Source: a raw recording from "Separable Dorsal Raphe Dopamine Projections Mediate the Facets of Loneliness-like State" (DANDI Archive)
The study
The authors ask how dorsal raphe dopamine input and 24 h of social isolation affect the way central amygdala neurons represent social and non-social stimuli. Sessions were run group-housed, with or without red light on the dopamine axons in the amygdala, and after isolation.

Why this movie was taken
It is one session of many, not chosen for its content and possibly uneventful. Male DAT-Cre mouse C398 (dominant rank, group-housed) moves freely in a three-chamber arena; its dorsal raphe dopamine neurons express ChrimsonR, but the red light is off. Central amygdala neurons express GCaMP7f (brighter when active), imaged by one-photon miniature microscope through a GRIN lens. Left: spatially filtered fluorescence. Right: each pixel minus its 25th percentile in this clip. Any outer ring is the lens rim, which can flicker with motion; dark halos round active cells come from the filter. The authors band-pass filtered and motion-corrected the movie. The clip (200 frames, 0 to 59.7 s, about 0.3 s apart, each averaging 6 raw frames) starts 7.5 min into a 16 min recording, by protocol with an unfamiliar juvenile mouse and a new object under cups. Approach times are not given. Scale not recorded; orientation may be rotated or mirrored.

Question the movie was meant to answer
Does fluorescence in the central amygdala change while the mouse explores, and if so where and when?

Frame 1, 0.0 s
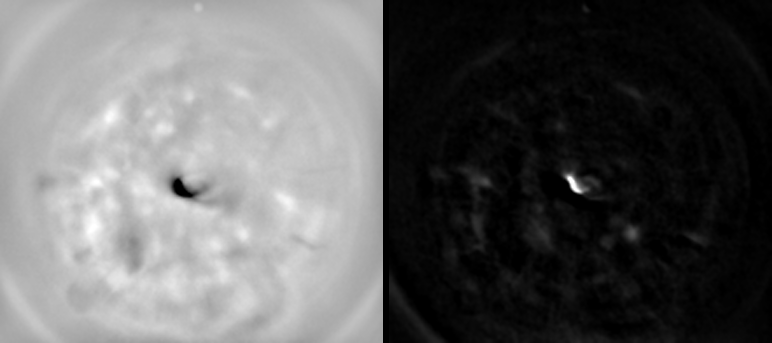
The central amygdala is a mostly GABAergic nucleus whose neurons inhibit one another [PMC5364643] and project to brainstem and extended-amygdala targets, helping turn salient stimuli into approach, avoidance and arousal. Dorsal raphe dopamine axons end among these cells, where dopamine can adjust their excitability through D1- and D2-type receptors; in slices the same axons also release glutamate [PMC4752823]. With the red light off, any release here should be the animal's own. When a neuron fires, calcium enters through voltage-gated channels and binds GCaMP7f, so brightening reports spiking indirectly; at 0.3 s per frame, single spikes merge into transients. The session asks which neurons respond as this group-housed mouse meets a juvenile or an object.

At the start, the population looks mostly quiet relative to its own low baseline. One compact, soma-sized spot below and to one side of the centre stands clearly above baseline, with two fainter neighbours, and is probably an active neuron. A weaker elongated spot far above the centre could be another cell. The patchy brightness in the filtered view mixes resting GCaMP with out-of-focus neuropil, so it does not by itself indicate firing. The strongest difference signal is a crescent on the edge of a very dark structure. The same field in another session of this mouse lacks that structure, so it is more likely debris or a bubble in the light path than a blood vessel, and the crescent probably marks a small shift rather than neural activity.

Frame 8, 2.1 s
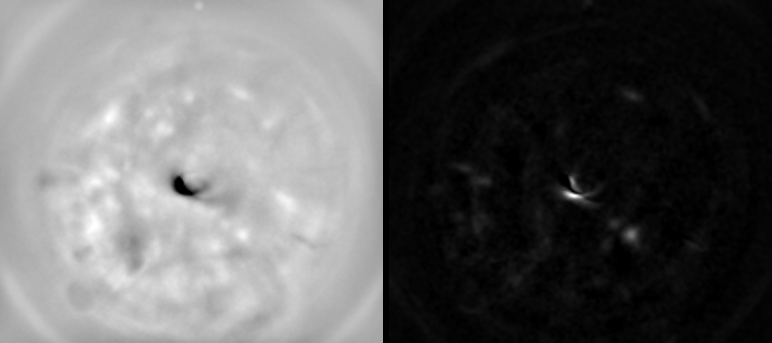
The soma-sized source below the centre is probably a neuron that keeps firing or has fired again. It stays above its baseline throughout and brightens modestly toward 2.1 s without changing position, as expected if calcium enters faster than the cell pumps it out. Two dimmer spots flank it, and the one nearer the dark structure becomes clearer late in the interval. These may be neighbouring cells with weak activity, but scattered light from the brighter cell could contribute. No broad population response appears, and without approach times this activity cannot be tied to the juvenile or the object.

The central crescent behaves differently. From about 1.5 s its original edge fades while a second bright band grows along the adjoining lower edge of the dark structure. That swap supports a small residual displacement, probably brain motion as the mouse moves, rather than a calcium transient. Faint diffuse patches on the opposite side fade over the same period, so they may be partly motion too.

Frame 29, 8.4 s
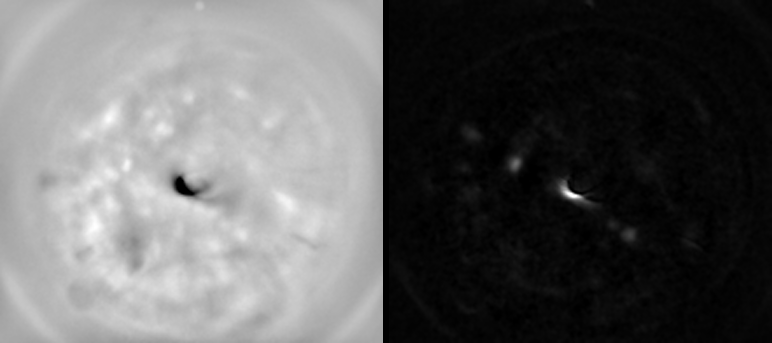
A second neuron, across the dark structure from the first, probably begins a bout of firing. A separate diffuse glow about one soma away appears by 4.2 s; the neuron itself forms a compact spot by 5.4 s, strengthens to a peak near 7.2 s and persists at 8.4 s. GCaMP7f usually rises and decays faster than this, so repeated spiking is likelier than one brief burst. Motion is a poor explanation: the central crescent at 6.3 and 7.2 s looks much as it did at 2.1 s, when this spot was absent. The elongated haze beside the cell fades by 8.4 s while the soma stays bright, so it is probably a different source, such as a deeper cell, a process or neuropil.

The first neuron peaks at 3.0 s, then dims gradually but remains above baseline, suggesting its firing is tapering. A weak, blurred source on its side of the structure rises around 3.0 to 4.2 s and then fades. Farther out from the second neuron, toward the field edge, another small source appears within 7.5 to 8.4 s, probably a further cell. Activity is thus staggered across a few cells. Mutual inhibition could contribute, but this overlap does not demonstrate it.

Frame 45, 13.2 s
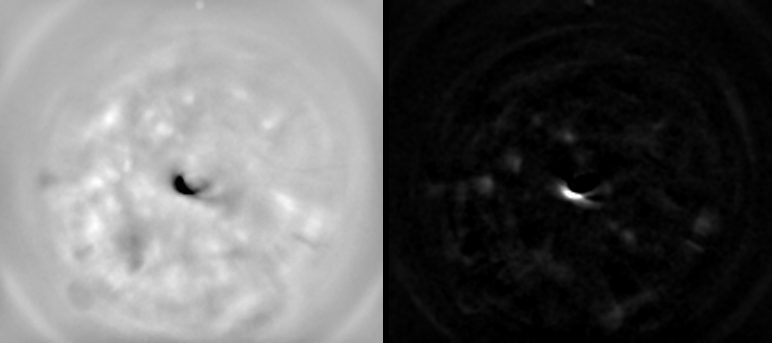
Activity is probably passing to other central amygdala neurons as the first two quieten. The second neuron dims and loses its compact core from about 9.9 s, as expected if spiking slows and calcium is cleared, and the first continues its slow decline. Near the second neuron, on the side away from the dark structure, another soma-sized source emerges by 11.7 s, is brightest near 12.6 s and persists. A broader source near the far edge of the field, beyond the first neuron, builds from about 9 s to 12.3 s; its blurred outline suggests a deeper cell or neuropil. These rises in separate places fit different cells being recruited, perhaps by shared input, but the stimulus is unknown.

The elongated band near the lower margin grows over the same seconds, while the crescent changes little, so activity in a process or neuropil is likelier than motion. At 13.2 s the central crescent splits while streaks and rim arcs strengthen together, marking a tissue displacement. A small spot above the dark structure is clearest then, but it had been rising since about 12 s, and a similar displacement at 4.2 s did not reveal it, so it is probably another neuron firing.

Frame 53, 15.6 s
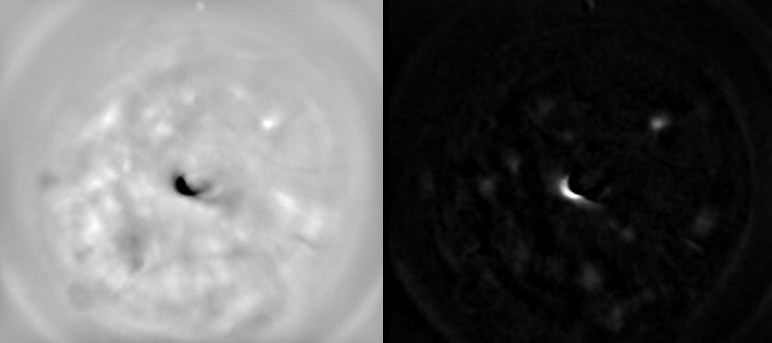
A previously quiet central amygdala neuron probably starts a bout of firing, and it already matches the strongest earlier cells. It lies well away from them, on the opposite side of the field from the lower-margin band. It begins to brighten at 12.9 to 13.2 s, is a distinct spot by 14.1 s and is still climbing at 15.6 s. It also stands out in the filtered view, where a resting cell was already visible. Its steady, stationary rise over nearly 3 s suggests repeated spikes adding calcium faster than it is cleared.

The second neuron and its neighbour dim by 15.6 s, so activity again shifts between cells, though whether inhibition links them is unknown. A diffuse source between the dark structure and the lower margin appears within 14.4 to 15.3 s, perhaps a deeper cell.

The small spot above the dark structure peaks near 13.5 s and then loses about half its strength smoothly by 15.6 s. This quick rise and slower fall, not repeated at other times when the tissue sat in the same place, fit a short neuronal transient better than motion.

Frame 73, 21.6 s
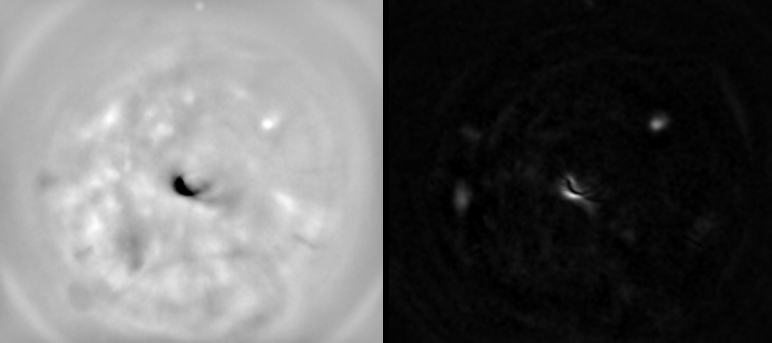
A further central amygdala source, probably a neuron, becomes active as the cell that started near 13 s passes its peak. The new source lies beyond the second neuron and its neighbour, toward the edge of the field. It begins near 17 s, peaks at about 19.5 s and remains bright at 21.6 s. It appears while the central crescent still looks as it did at 15.6 s, and it outlasts the crescent's later shift and split, so motion is an unlikely cause. Its elongated outline could be a soma with a proximal dendrite, two overlapping cells, or off-axis lens blur.

The earlier cell keeps brightening until about 17.7 s, so spikes probably continue to outpace clearance for nearly 5 s. It then fades slowly, losing about a quarter of its peak by 21.6 s. Meanwhile the second neuron, its neighbour and the diffuse source toward the lower margin fade, as expected when calcium is cleared. A small source near the field edge, where one appeared at 8.4 s, brightens again from 20.7 s.

Activity is now concentrated in two widely separated places. The first begins to fade while the second is still rising, but slow calcium clearance blurs when spiking stops, so this overlap neither shows nor excludes inhibition between them.

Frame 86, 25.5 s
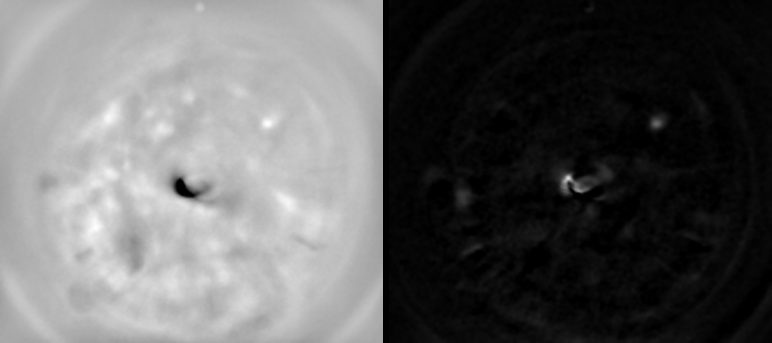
The two active central amygdala sources are probably winding down, and no new neuron clearly joins them. The compact cell that started near 13 s dims gradually, stays in place and is still well above baseline at 25.5 s. GCaMP7f alone would normally fall faster than this, so its spiking is probably tapering rather than stopping abruptly. Earlier cells faded almost as slowly, however, losing about two thirds of their signal in 8 to 10 s, so slow calcium clearance may contribute. The tissue gives a useful control: at 24.9 s the central crescent looks much as it did at 21.6 s, yet this cell is weaker, so displacement alone does not explain the loss. The elongated source across the field weakens less until 24.9 s. Its further drop at 25.5 s coincides with a shift, so that last step is uncertain. The small source near the field edge fades by about 23.4 s, a shorter event.

The brain probably moves twice. The crescent's lower edge strengthens through 24.3 s, with rim arcs clearest at 23.4 s, then recovers; by 25.5 s the opposite edge is bright and the lower one dark. This reversal fits back-and-forth displacement, perhaps as the mouse moves, and the short streaks at 25.5 s should not be counted as firing.

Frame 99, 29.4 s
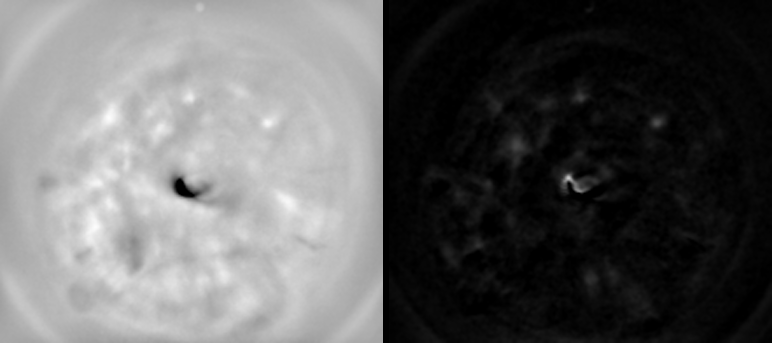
Another central amygdala source, probably a neuron, fires a brief burst. It lies between the dark structure and the lower margin, where a diffuse source appeared at 15.3 s, so it is probably the same cell active again. It starts after 25.5 s, is clear by 26.1 s, is brightest at 26.4 to 26.7 s, then fades to about 60% by 29.4 s. This quick rise and slower fall suggest a short volley of spikes followed by calcium clearance. It appears while the central crescent is almost unchanged and outlasts the crescent's swing at 26.7 s, so motion is unlikely to explain it.

The two earlier sources keep winding down: the compact cell holds about 40% of its peak, and the elongated one is hard to separate from its surroundings by 28.8 s.

A more distributed response is then starting. A glow above and to one side of the dark structure gains a brighter centre between 28.8 and 29.4 s, and a compact spot farther above the structure brightens within about 0.6 s, probably another neuron's short burst. Two patches near the burst cell, toward the lower margin, also begin to grow. The crescent changes little, so several cells or their neuropil are probably becoming active, perhaps through shared input.

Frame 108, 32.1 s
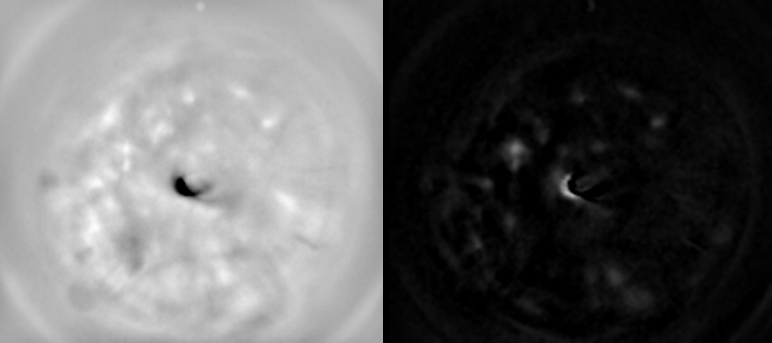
Several central amygdala sites brighten together, making this the most widespread response so far, and one strongly firing neuron dominates it. The glow seen starting at 29.4 s sharpens into a soma-sized core by 30.6 s, peaks near 31.5 s and stays bright at 32.1 s, also standing out in the filtered view. The central crescent looks alike at 29.4 and 31.2 s, yet this source is much brighter at the later time, and it outlasts the crescent's shift at 31.8 s, so motion is a poor explanation. Its short tail sits exactly where the second neuron was active at 5.4 to 8.4 s, so the tail is probably that cell firing again beside it, while the surrounding haze may be neuropil or scattered light.

An elongated source between the cell that started near 13 s and the small spot above the dark structure brightens steadily through the interval. The source beside the second neuron, last bright near 12.6 s, also strengthens. Toward the lower margin, the patch that burst near 26.7 s fades while two adjacent diffuse patches grow to a peak near 31 to 32 s. So many sites rising while the tissue is nearly still could reflect shared input, but with no approach times the trigger remains unknown.

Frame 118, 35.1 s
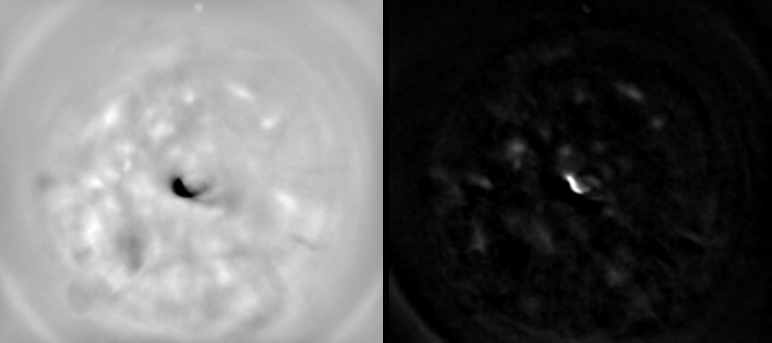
The strongly firing central amygdala neuron is past its peak, while activity continues elsewhere. It and the adjoining second neuron dim slowly and smoothly, and by 35.1 s the main cell is still at about two thirds of its peak. Such a slow fall suggests that spiking tapers, or that calcium is cleared slowly after it stops. The elongated source that rose through 29 to 32 s stays active and is clearest from 34.2 s, as the nearby cell that started near 13 s weakens. The diffuse patches toward the lower margin also lose strength by 34.2 s, leaving a small core.

Two weak sources next to the dark structure become clearer. One, on the side toward the strongly firing neuron, is distinct by 33.6 s and survives the later displacement, so it is probably a neuron. The other, off the structure's lower edge, builds gradually from about 31.5 s to 34.5 s, then loses nearly half its signal in one frame at 35.1 s. That step is motion, but the gradual rise before it leaves a weakly active neuron possible.

From 34.5 to 35.1 s the crescent flips to the opposite edge, indicating tissue movement, so the new streaks and broad patches at 35.1 s are not evidence of firing.

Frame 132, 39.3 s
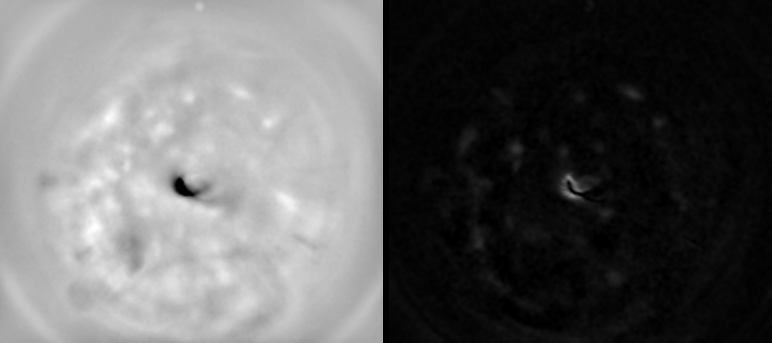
The central amygdala population is probably quietening, with no strong new burst. The neuron that peaked near 31.5 s keeps dimming and holds a little over a third of its peak at 39.3 s. The crescent stays on one edge of the dark structure from 35.1 to 38.7 s, so this decline with the tissue nearly still fits slowing spiking and calcium clearance. The weak source beside the structure also fades. The elongated source farther above loses about a third of its signal, more slowly than the main cell, so it may still fire at a low rate.

The lower-edge source remains faintly visible after the 35.1 s step, weakens, and is clearer again at 39.3 s, so a weakly active neuron remains possible. A small source beyond the main neuron, toward the field edge, rises from about 35.4 to 36.6 s and persists through 39.3 s, becoming elongated. It lies where brief signals appeared at 8.4 and 21.6 s and rises after the flip is complete, so it is probably the same cell, weakly active again.

At 39.3 s the crescent swings back as the broad patch and streaks present since 35.1 s fade or vanish, supporting a held displacement, perhaps a sustained head posture, as their main cause.

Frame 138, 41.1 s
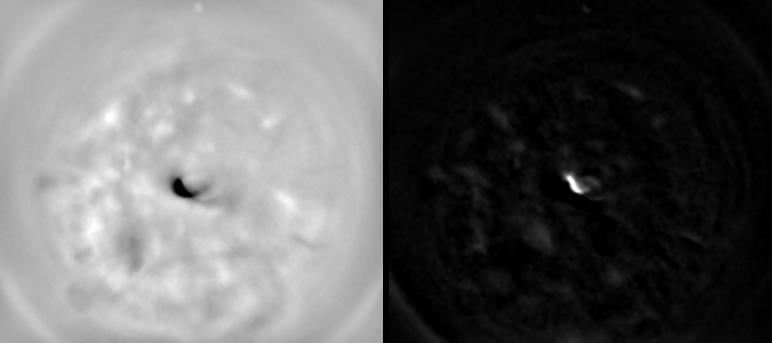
The brain probably shifts again, and no central amygdala neuron clearly starts firing. The crescent strengthens along the dark structure's lower edge through 39.9 s, then flips to the opposite edge by 40.2 s and moves a little further through 41.1 s. A broad patch between the structure and the lower margin appears in that same step with the streaks, then barely changes. GCaMP7f signals in separate cells would rarely jump and hold together like this, so a held displacement, as at 35.1 s, explains them better.

The source off the structure's lower edge dims abruptly at the flip and is nearly gone by 41.1 s. Motion explains the step, but at a similar displacement at 35.1 s this source was about twice as bright, so a weakly active neuron that is now falling silent remains possible.

The neuron that peaked near 31.5 s has fallen to under a third of its peak, consistent with calcium clearance. The elongated source above the dark structure thins to a streak, so its activity is hard to judge. An elongated patch beyond the main neuron strengthens between 40.2 and 41.1 s, just as the displacement reaches its extreme, so motion is the likelier cause.

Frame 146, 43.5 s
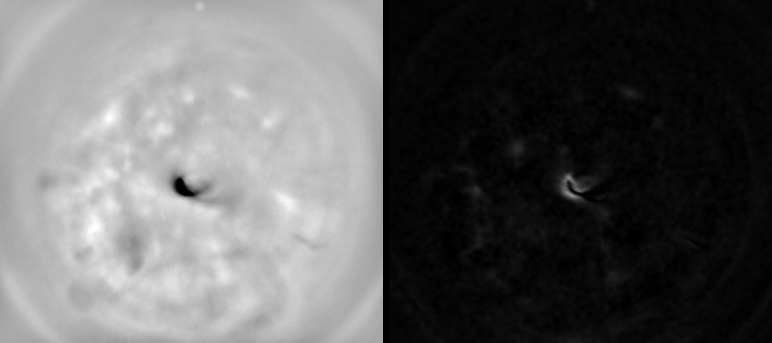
A central amygdala neuron probably resumes weak firing, at the site of the cell that peaked near 31.5 s. Its slow decline stops at about 41 s, and the spot regains roughly a tenth of its peak height by 42.6 s while the crescent changes little. It then remains through 43.5 s as the tissue shifts back, so motion is a poor explanation. The slow, small rise suggests a few spikes rather than a strong burst.

A second, weaker rise may be starting between the dark structure and the lower margin, at the site of one of the dim spots that flanked the first neuron early on. It is at baseline until about 42.3 s and slightly above it by 43.5 s, too faint to assign yet.

The elongated patch beyond the main cell fades by 41.7 s, as the displacement eases from its extreme, so motion explains it better than a transient. The elongated source above the dark structure is still faintly visible at 43.5 s, consistent with low-rate firing.

Between 42.6 and 43.5 s the crescent swings partly back toward the dark structure's lower edge, and the broad patch toward the lower margin disappears as the streaks weaken. Their joint loss supports the held displacement inferred from 40.2 s. No population-wide response appears.

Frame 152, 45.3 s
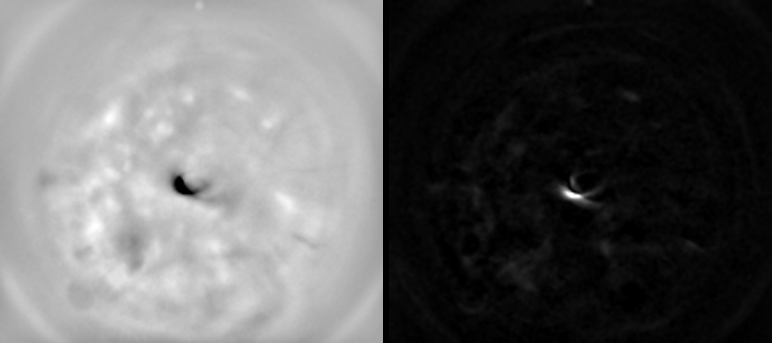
A central amygdala neuron between the dark structure and the lower margin probably begins to fire, weakly at first. It lies where one of the dim spots flanked the first neuron early in the recording. Its signal was just detectable at 43.5 s and nearly doubles by 45.3 s in a smooth climb. The brain shifts meanwhile: the dark structure's lower edge brightens through 44.7 s, then a second, curved band opens above it by 45.0 s as the rim arcs strengthen. Displacement is still a poor explanation for this spot, because it rises steadily whether the crescent is moving or pausing, and at a similar displacement at 39.9 s it was absent.

The weakly active neuron at the site of the 31.5 s peak stays faintly visible through 44.7 s, despite the growing shift, which supports a real low-level response. It is weaker by 45.3 s, as expected if spiking slows. The elongated source above the dark structure persists as a small streak, so low-rate firing remains possible.

A diffuse patch toward the lower margin also grows to 45.3 s. It strengthens along with the displacement but more than similar shifts produced earlier, so motion and weak neuropil or deeper-cell activity may both contribute.

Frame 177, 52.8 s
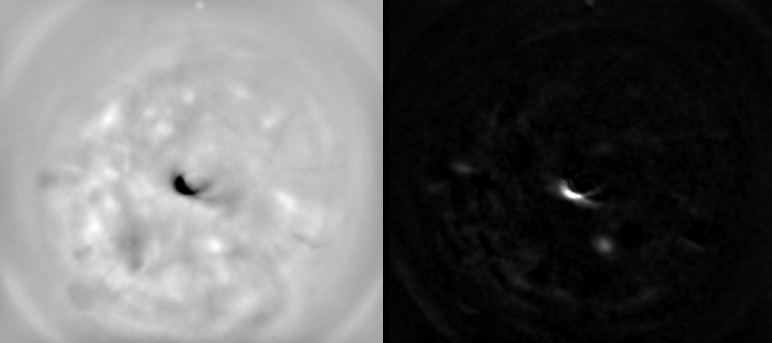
A central amygdala neuron between the dark structure and the lower margin, faint since about 43 s, builds up a strong and prolonged response. It is a soma-sized source by 47.7 s, keeps brightening to a peak near 50.4 s and is only slightly weaker at 52.8 s, also brightening in the filtered view. It holds its place while the crescent's shape changes at 47.7 s and returns by 49.2 s, so displacement is a weak explanation. A climb of about 8 s suggests repeated spikes adding calcium faster than it is cleared, until the two roughly balance. Its position matches one of the dim spots beside the first neuron at the start, not the first neuron itself, so it is a separate cell.

The diffuse patch toward the lower margin condenses by 49.2 s, then fades by 52.8 s. Earlier displacements like that at 50.4 s did not produce it, so a transient in a deeper cell or neuropil is likely. A small source near the field edge also strengthens gradually, more than matching earlier displacements would give, so a weak cell is likelier than an edge effect. The elongated source above the dark structure is nearly lost, consistent with slowing activity.

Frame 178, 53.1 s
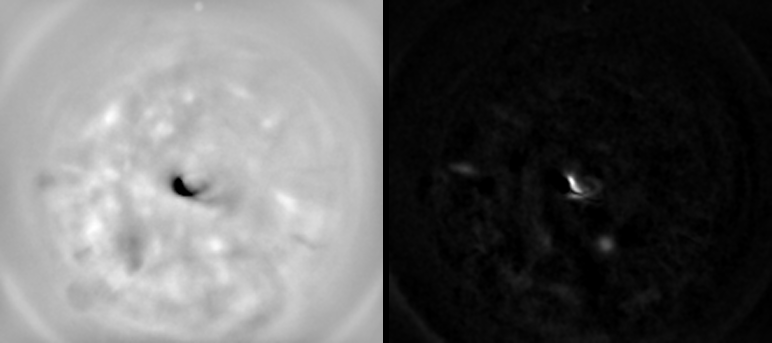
The brain probably moves abruptly, while the central amygdala neuron between the dark structure and the lower margin remains active. Within 0.3 s the crescent leaves the structure's lower edge for the opposite side and splits into a short band with a faint loop. A flip this fast, with light lost on one edge and gained on the other, fits tissue displacement rather than calcium entering and leaving cells.

The neuron stays compact and about as bright as at 52.8 s, apart from a slight positional offset that probably belongs to the same movement. Its persistence strengthens the case for a real calcium signal, though one step cannot show whether it is still spiking or only clearing calcium slowly.

The small source near the field edge survives but lengthens beside its dark neighbour, so a weak cell and an edge effect both remain possible. Faint patches toward the lower margin rearrange with the flip and are not evidence of new firing.

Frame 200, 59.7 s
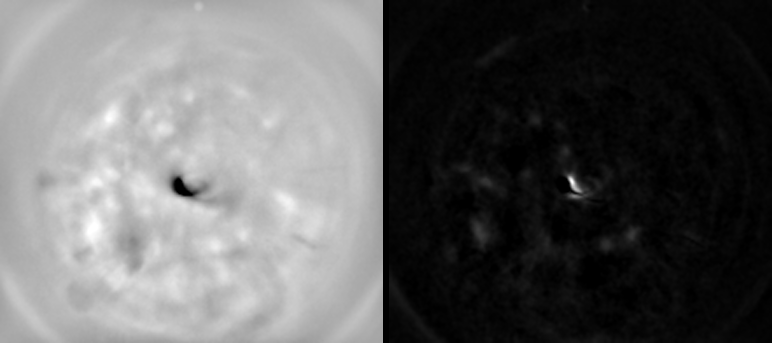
The central amygdala neuron that peaked near 50.4 s winds down, while sites that were active earlier light up again. Its soma stays compact and in place but dims steadily through the interval, to a little under half its peak at 59.7 s. The brain shifts at 54.3 to 55.2 s, when streaks appear, yet the crescent at 59.7 s looks much as it did at 53.1 s, so displacement does not explain the loss. Slowing spikes and calcium clearance fit better.

The first neuron, bright at the start, probably fires again: a spot at its site appears from about 57 s and slightly outshines the fading neuron at 59.7 s. This handover could involve local inhibition, but timing alone cannot show it. The cell beside the second neuron, bright near 12.6 s, also returns, rising within 55.2 to 56.4 s and staying bright, while the weaker source nearer the field edge fades. The source just above the dark structure that was clear at 33.6 s brightens from about 57 s, with fainter spots farther above.

A broad source across the dark structure, beside a large shadow, steps up with the shift at 53 to 55 s but keeps growing afterwards, so a deeper neuron or neuropil probably adds to the motion. Several sites reactivate within about 4 s, which could reflect shared input, but no link to the juvenile or object is known.

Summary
Central amygdala neurons, mostly GABAergic, combine excitatory input, mutual inhibition and neuromodulators such as dopamine to shape approach and avoidance. Spiking admits calcium, which brightens GCaMP7f. Over this minute, activity was mostly sparse and staggered. The first neuron peaked at 3 s and a second at 7.2 s, followed by weaker sources near 12 to 13.5 s. A compact neuron, the brightest of the clip, rose from about 13 s, peaked at 17.7 s and then faded slowly, overlapping an elongated source that peaked at 19.5 s. A short burst peaked near 26.5 s. Between 28.5 and 32 s activity was most widespread: a strong neuron peaked at 31.5 s, the second neuron fired again beside it, and several other sites rose with it. After a quiet spell near 40 to 45 s, another neuron climbed from about 43 s to 50.4 s and then dimmed. In the last 4 s, the first neuron and other earlier sites became active again.

The tissue also shifted repeatedly relative to the optics, notably at 35, 40 and 53 s. The central dark structure moves with the lens rim, while cells shift slightly the other way, so it is probably debris or a bubble in the light path; these shifts account for the crescent and most streaks.

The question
The movie answers it partly. Fluorescence does change, mainly at separate soma-sized sites rather than across the whole population. The clearest cases are the cell that rises from 13 to 17.7 s (15.6 s frame), the neuron at 30.6 to 32.1 s (32.1 s frame) and the climb from 43 to 50.4 s (52.8 s frame, just past its peak). At 43.5 s, by contrast, little is active. These sources hold their places, and their changes do not follow the crescent. The large central change is displacement. Without approach times, nothing can be assigned to the juvenile, object or exploration. Baseline subtraction also hides constant activity, and one clip cannot support a comparison with light-on or isolated sessions.

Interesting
1. Some neurons brighten within about 1 s, as at 26.5 s, whereas others climb for 5 to 8 s; yet most then fade slowly, by about two thirds in 4 to 13 s. The different rises could reflect short versus persistent input; the slow falls could be tapering spikes or slow calcium clearance. I am fairly sure of the time courses, not of the cause. Spike inference from extracted traces, then slice recordings from identified cell types, could test it.

2. Active sources change over time, often overlapping, with one episode at 28.5 to 32 s when several rise together. They could carry different stimuli or behaviours, share input, or compete through local inhibition. I am moderately sure of the sequence and unsure of any interaction. Compare pairwise timing with time-shifted traces across the session, align it to tracked behaviour, then silence defined GABAergic cells.

3. The same sites fire more than once: the first neuron at 3 s and from 57 s, the second at 7 and 31 s, the cell beside it near 12.6, 34 and 58 s, and the burst cell at 15.3 and 26.5 s. Displacement is an unlikely cause for the first neuron, because its site was dark at 35, 41 and 56 s when the tissue sat in the same place. I am fairly confident that sites recur, but not why. Extract these cells across the session and test whether each recurrence follows a particular behaviour.

